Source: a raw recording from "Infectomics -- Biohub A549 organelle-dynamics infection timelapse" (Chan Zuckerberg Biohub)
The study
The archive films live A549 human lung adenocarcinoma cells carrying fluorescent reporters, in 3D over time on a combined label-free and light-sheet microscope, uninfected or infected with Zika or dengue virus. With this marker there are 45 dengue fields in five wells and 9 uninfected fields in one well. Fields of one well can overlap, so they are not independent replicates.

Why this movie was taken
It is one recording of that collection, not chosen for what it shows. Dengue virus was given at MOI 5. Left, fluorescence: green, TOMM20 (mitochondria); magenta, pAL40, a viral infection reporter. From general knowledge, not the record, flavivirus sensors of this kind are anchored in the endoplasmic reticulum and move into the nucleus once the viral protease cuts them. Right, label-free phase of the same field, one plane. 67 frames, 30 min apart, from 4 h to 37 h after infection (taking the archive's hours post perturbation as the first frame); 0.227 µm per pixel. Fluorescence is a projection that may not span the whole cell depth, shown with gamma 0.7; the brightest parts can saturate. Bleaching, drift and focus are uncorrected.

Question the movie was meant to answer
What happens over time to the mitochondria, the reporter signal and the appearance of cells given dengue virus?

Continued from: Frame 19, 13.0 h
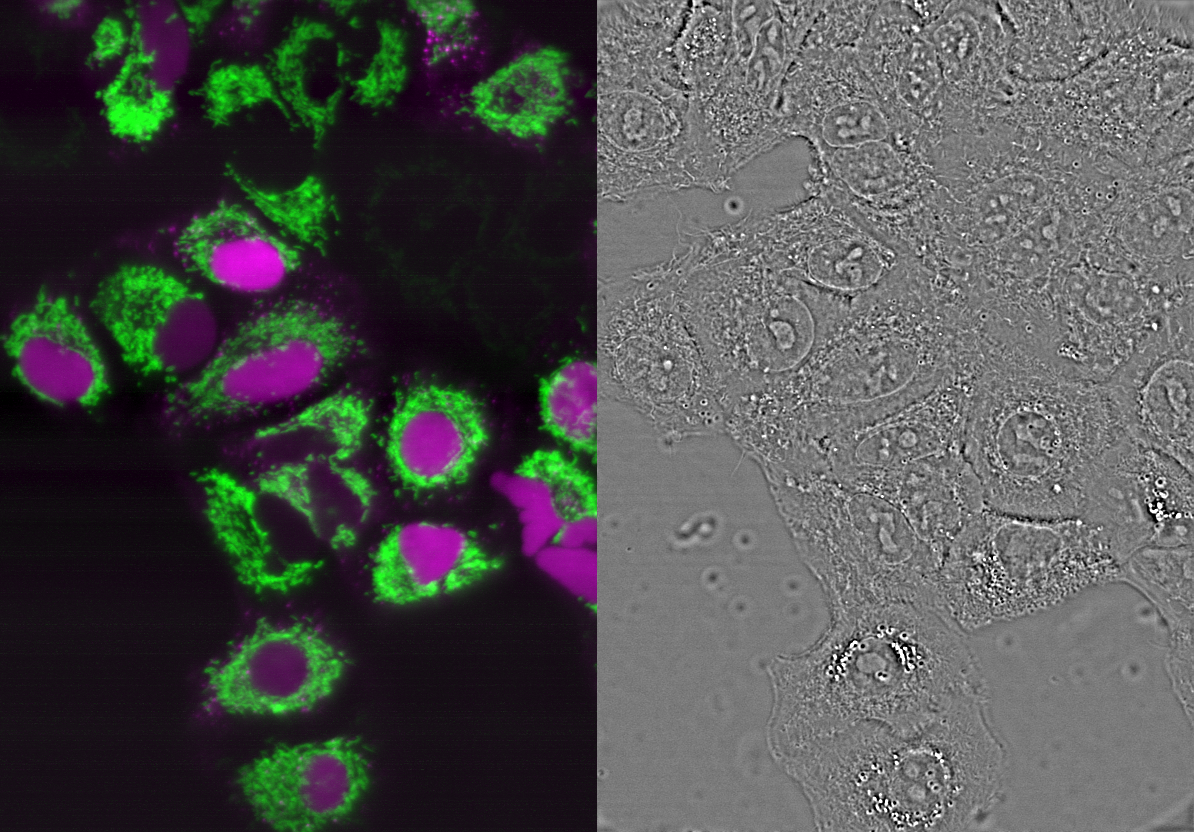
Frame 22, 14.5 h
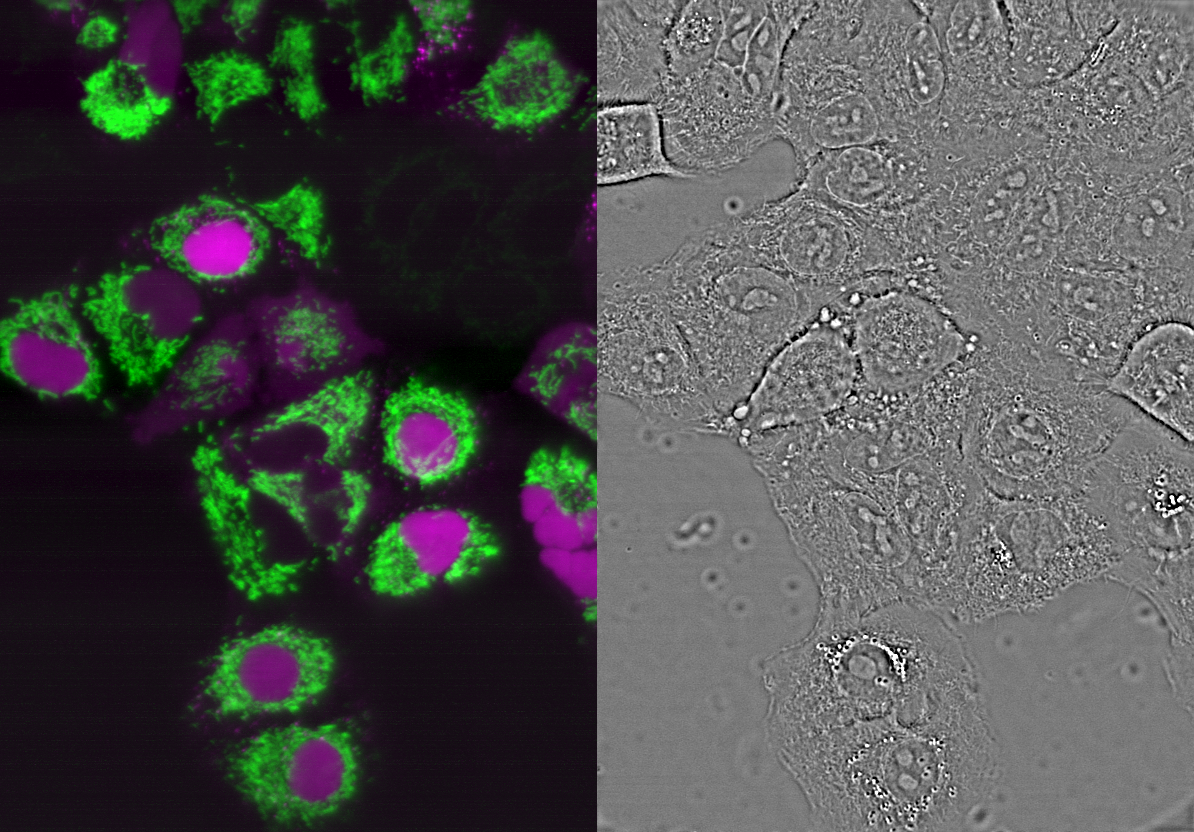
The large, flat cell near the cluster's centre divides, and its reporter shows that the nuclear pool is soluble. At 13.5 h reporter still fills the nucleus; at 14.0 h the cell is a sphere, and reporter has spread through the cytoplasm, as expected once the nuclear envelope breaks down. Its mitochondria are now short, separate rods around a central clearing, probably the chromosome region. This resembles normal mitotic fission, so it need not be viral damage. By 14.5 h two blebbing daughters hold mostly diffuse reporter, with only a small nuclear patch, so re-import is incomplete.

The cell whose nucleus had brightened on the right of the cluster, now at the right edge, loses that nuclear contrast by 14.5 h as it thickens and reporter mixes with scattered mitochondria, so it is probably also in mitosis.

Both of the two lowest cells brighten in their nuclei without dividing. The lower gains about a quarter, and the upper, which had lagged, gains about 70% from 13.0 to 14.5 h while its perinuclear reporter falls. This fits continued cleavage and import, with each cell on its own clock. Non-dividing cells keep largely tubular networks.

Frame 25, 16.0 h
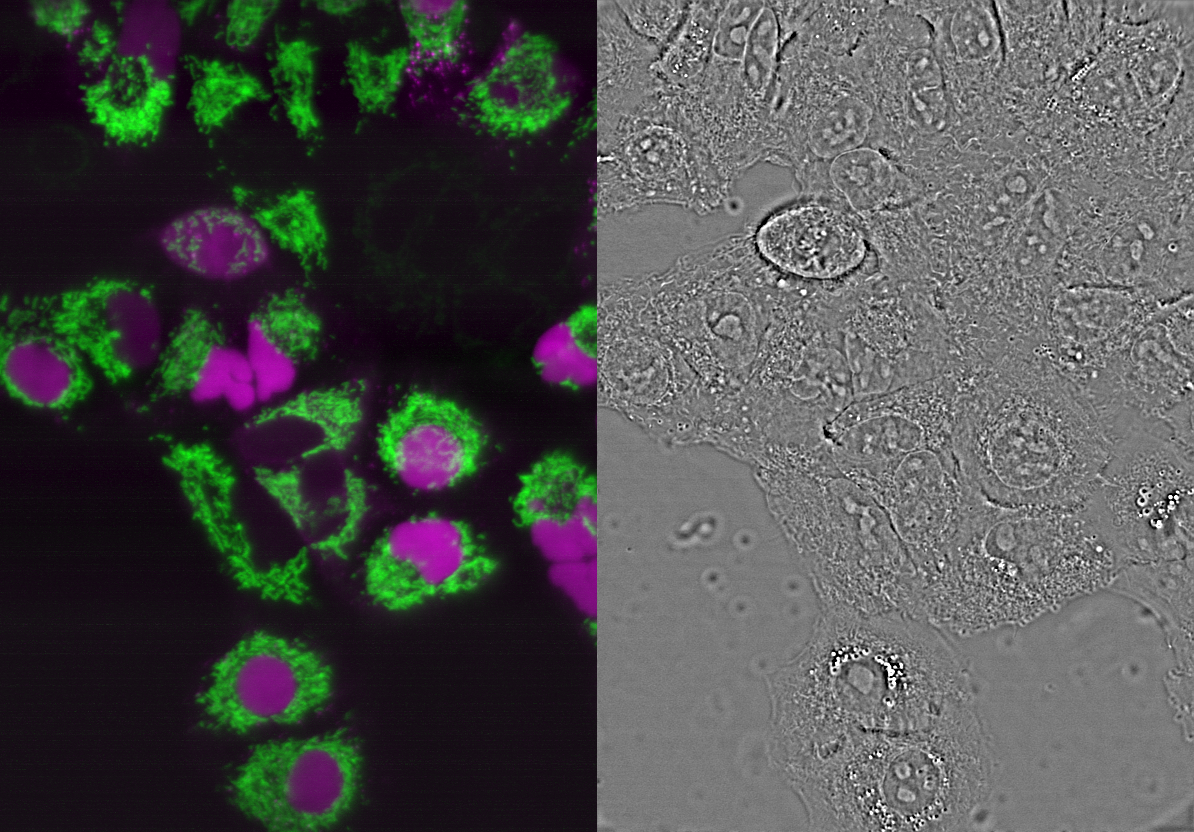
The flat cell's daughters finish rebuilding their nuclei and pull the reporter back in: diffuse at 14.5 h, it fills both nuclei by 15.0 h and nearly empties from the cytoplasm. Such fast recovery fits import of a soluble pool that survived mitosis, so this brightening reflects concentration rather than new cleavage. Their mitochondria gather into compact clusters beside the nuclei. By 16.0 h one nucleus is clearly lobed, like those of the earlier right-edge daughters; faulty segregation or uneven envelope assembly is possible, but neither is shown.

The right-edge cell was indeed dividing: two daughters appear at 15.0 h, and reporter fills the visible nucleus by 15.5 h.

The reporter-rich cell then rounds up between 15.5 and 16.0 h. Reporter spreads through its cytoplasm and its mitochondria become short and scattered, as expected at mitotic entry. Even strong nuclear reporter therefore does not block cycling. Non-dividing neighbours keep tubular networks, giving no sign of infection-linked fragmentation.

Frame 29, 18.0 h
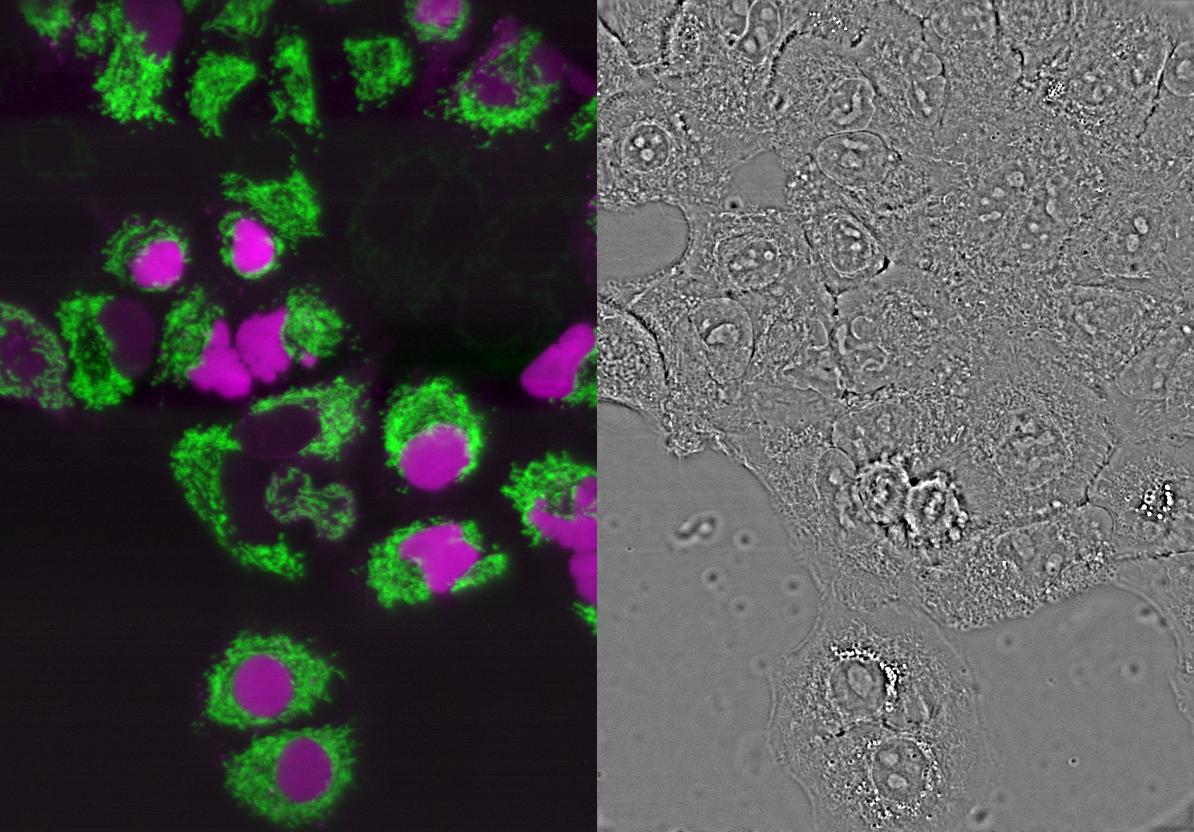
The reporter-rich cell completes division, and its daughters re-import the released reporter. At 16.5 h reporter is spread through both cells with only small nuclear patches; by 17.0 h it is concentrated in both nuclei, and it brightens further by 18.0 h. The nuclei are small, so re-import into less volume can explain this without new cleavage. Their short mitochondria become rings and crescents around the nuclei.

A reporter-poor cell lower in the cluster goes from spread at 17.5 h to two blebbing daughters at 18.0 h, with threadlike mitochondria in both. A reporter-bearing cell at the left edge thickens, and its reporter spreads among short mitochondria, probably as it enters mitosis. Cycling therefore continues whatever the reporter level.

The flat cell's daughters both have lobed nuclei that keep changing shape. A small reporter-filled body beside one since 17.5 h could be a micronucleus, which would favour faulty segregation, or a lobe joined out of view. Non-dividing cells keep tubular networks.

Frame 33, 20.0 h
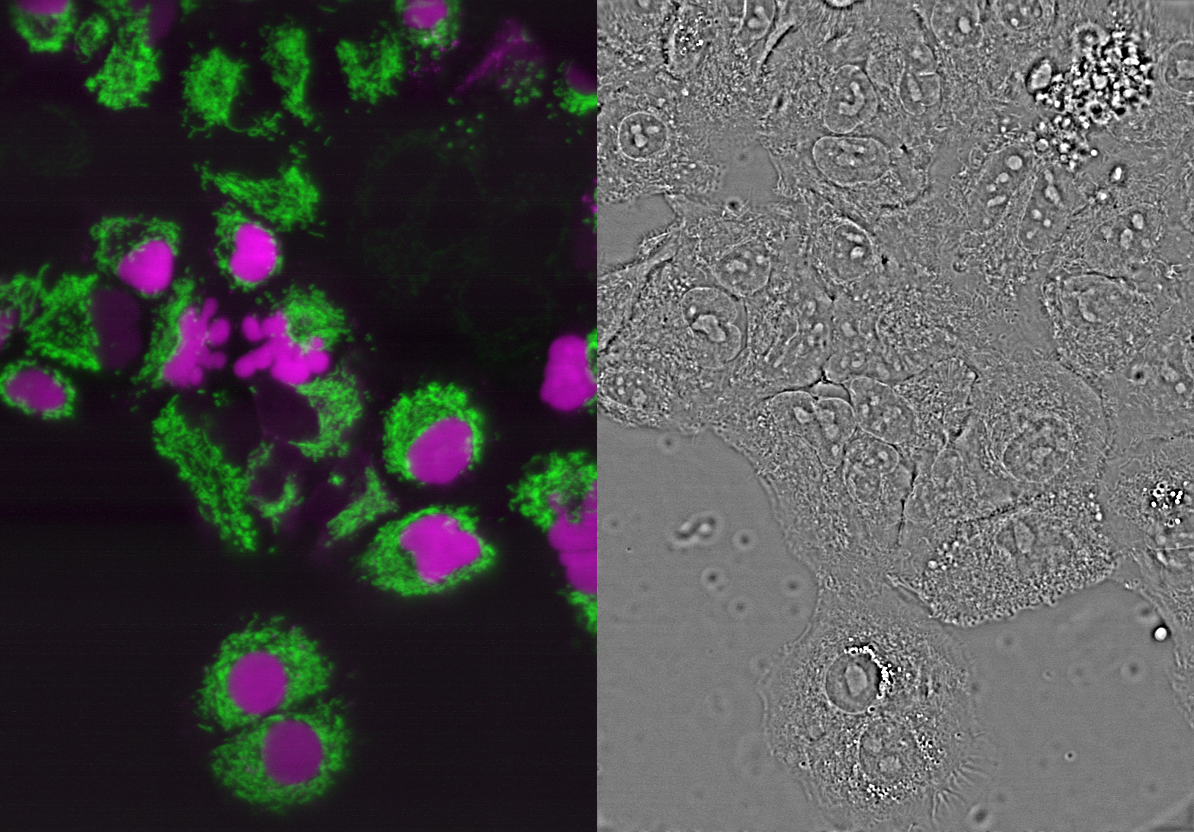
One cell dies and another briefly loses its nuclear barrier. The death, at the upper right, is abrupt: the cell still has a spread mitochondrial network at 18.5 h, but by 19.0 h it is a heap of blebs and vesicles with scattered TOMM20 fragments. This resembles apoptosis. Its nuclear reporter was modest but had risen by about half since 16.0 h, so infection is probable; it is lost at collapse, and the strip of reporter left beside the heap may belong to a neighbour. One death still cannot be pinned on dengue.

In the left daughter of the flat cell, reporter floods the cytoplasm at 18.5 h, then is back in the nucleus by 19.0 h. The cell stays spread, so transient nuclear envelope rupture and repair is more likely than mitosis. Both daughters' nuclei become more deeply lobed, and the suspected micronucleus may be one such lobe.

The left-edge cell probably finished mitosis, since a small cell with a reporter-filled nucleus appears there by 19.0 h. The reporter-poor daughters flatten, and their mitochondrial rings open into crescents. The lower-right cell thickens and turns granular at 20.0 h, but keeps its nuclear reporter and mitochondria. Other networks stay tubular.

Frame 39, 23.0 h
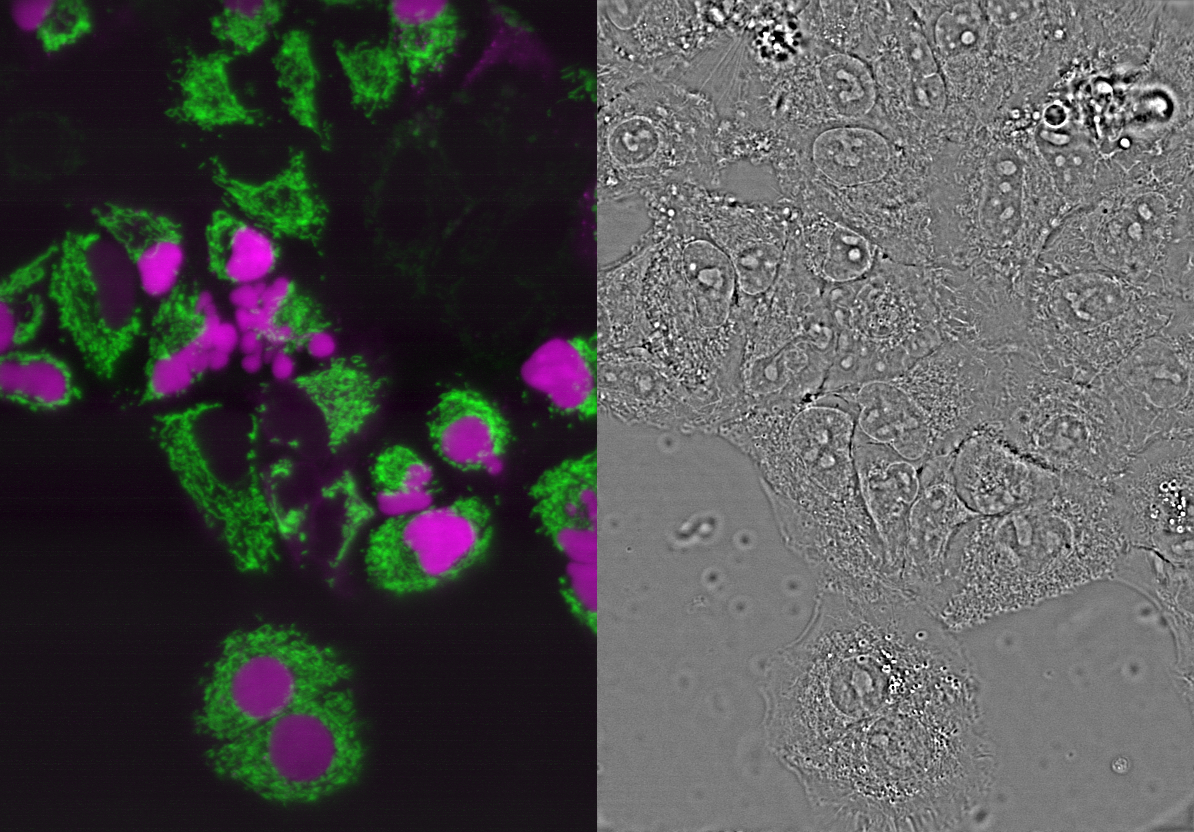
The cell that carried a ring of mitochondria around its reporter-filled nucleus, now on the right of the cluster, divides, and its released reporter is quickly re-imported. Its nucleus is intact at 20.5 h; at 21.0 h the cell is rounded, with diffuse reporter and short, scattered mitochondria. Two blebbing daughters appear by 21.5 h, and reporter concentrates in both nuclei by 22.0 h. By 23.0 h one nucleus is notched and crossed by mitochondria, and the other has a small bud, again suggesting imperfect segregation or envelope assembly.

The flat cell's right daughter now has a nucleus that looks like a cluster of round, separate bodies. Narrow bridges may still join them; the cell stays spread with mitochondria, so apoptosis is not evident.

The granular lower-right cell smooths out, making its change reversible. The lowest cell's perinuclear droplets have become small, scattered granules, while its upper neighbour's loosen but keep a partial arc beside the nucleus. The dead cell's debris swells into smooth bubbles, and a second blebbed heap at the top edge since 22.0 h may be another death. Surviving networks stay largely tubular.

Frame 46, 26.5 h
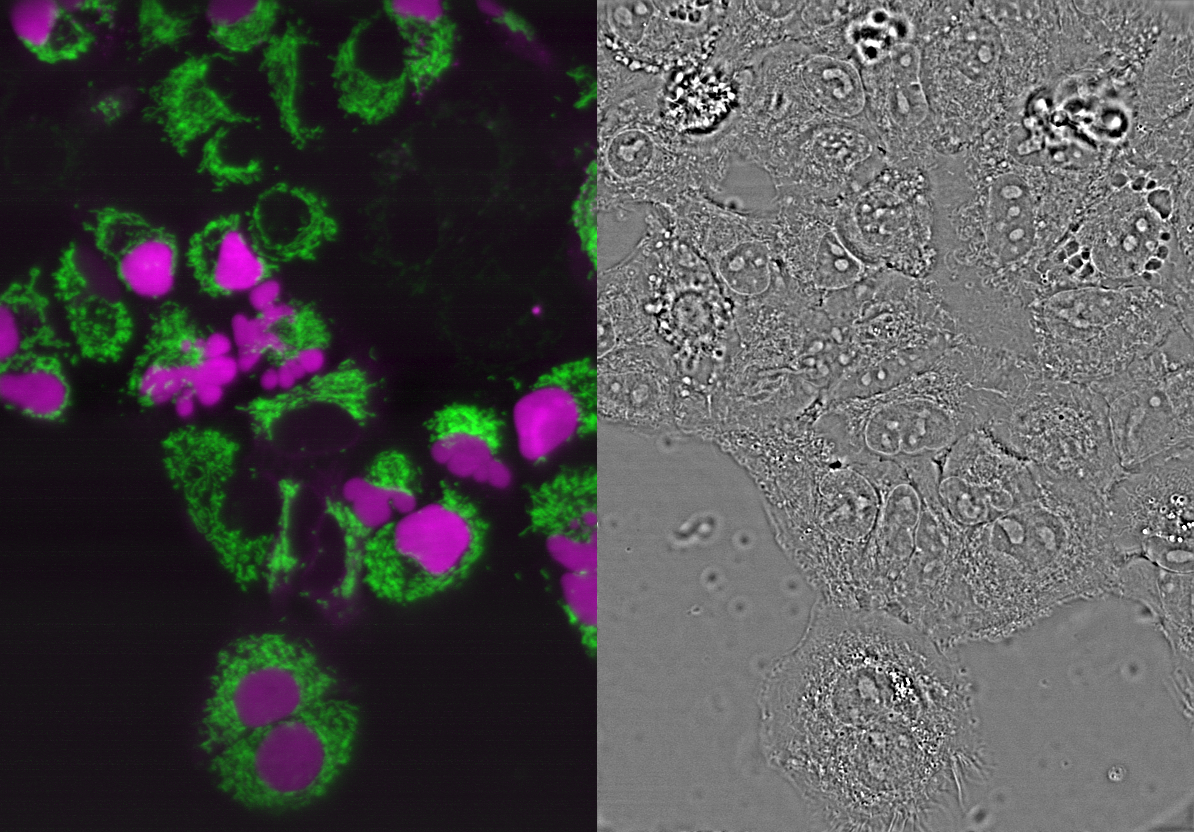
Cells continue to divide while others die. A reporter-poor cell above the cluster rounds up by 25.5 h and becomes two daughters by 26.0 h, with mitochondria in a ring around one dark nucleus and a crescent in the other. The cell at the left with weak nuclear reporter rounds up by 24.5 h, loses its nuclear reporter contrast and shortens its mitochondria, and is a sphere on retraction fibres at 25.0 h. It then re-spreads, granular and with mitochondria in two groups, so it too has probably divided.

The flat cell's daughters show petal-like nuclei, the left one now more subdivided. In the right one, outlying bodies draw back toward the others, which favours lobes joined by narrow bridges. The right-of-cluster daughters' nuclei also stay lobed, pressed against compact mitochondrial caps; microtubule pulling around the centrosome could deform them.

The blebbed heap at the top separates into two drifting bodies, supporting death there. One dim-TOMM20 cell abruptly gains large vacuoles at 26.5 h, perhaps swollen endosomes or dilated ER; viral stress is possible. Networks in non-dividing cells remain largely tubular.

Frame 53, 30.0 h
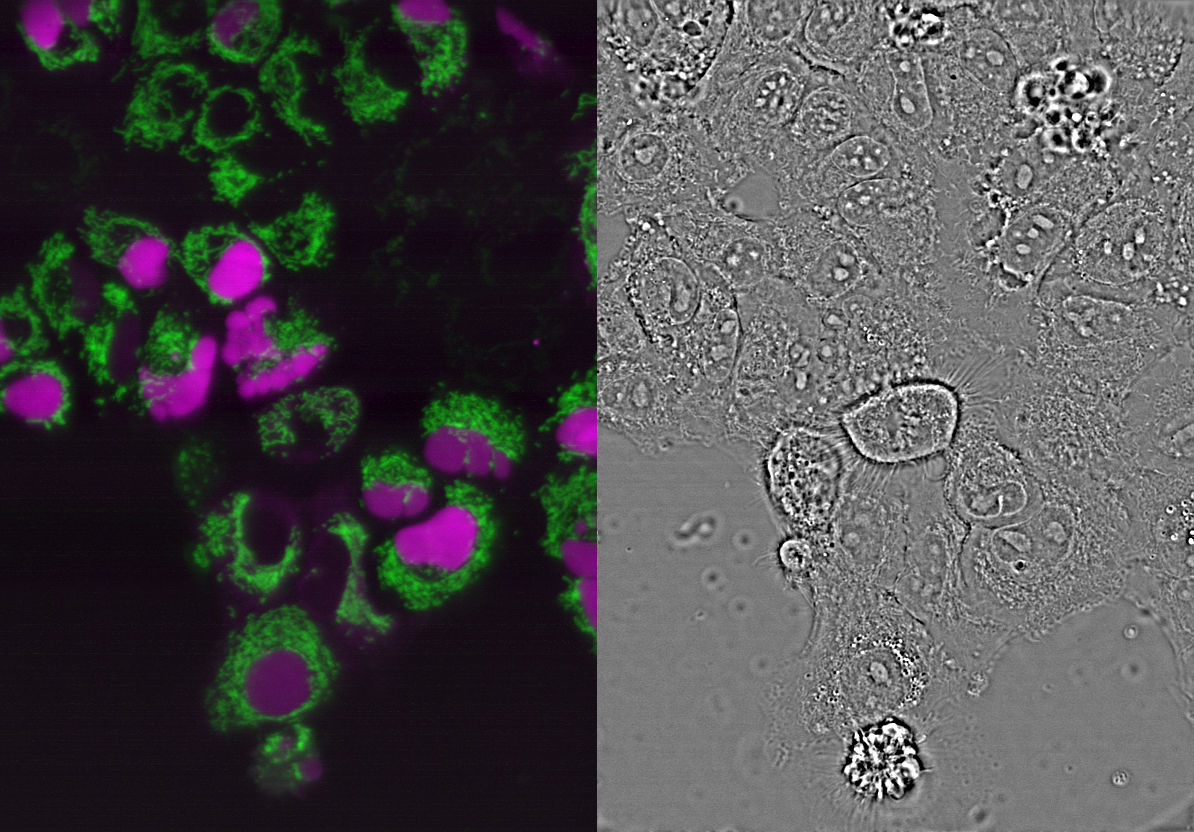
Two cells collapse between 28.0 and 29.0 h while two others enter or finish mitosis. The two lowest cells draw up together on retraction fibres at 28.5 h; by 29.0 h the lower is a blebbed, granular heap with only a small reporter remnant, whereas the upper re-spreads and keeps its network, nuclear reporter and an arc of perinuclear droplets. A reporter-poor cell at the cluster's left margin is granular by 28.5 h, its mitochondria shorter and more separate around the nucleus. At 29.0 h it has thickened and shed a round bleb, and its network is faint TOMM20 specks. Both look like apoptosis, and in the second cell the network breaks up before collapse. Death does not track nuclear reporter, and a viral cause remains unproven.

A large reporter-poor cell near the top loses its clear nucleolus at 28.5 h, is two blebbing daughters at 29.0 h, and by 29.5 h its mitochondria ring both nuclei. Another, near the centre, rounds at 30.0 h with threadlike mitochondria around a central clearing, probably in mitosis.

The flat cell's daughters partly gather their nuclear lobes into broader, joined bands, favouring connected, deformable nuclei. The dim-TOMM20 cell loses its large vacuoles and stays spread, so that stress was reversible.

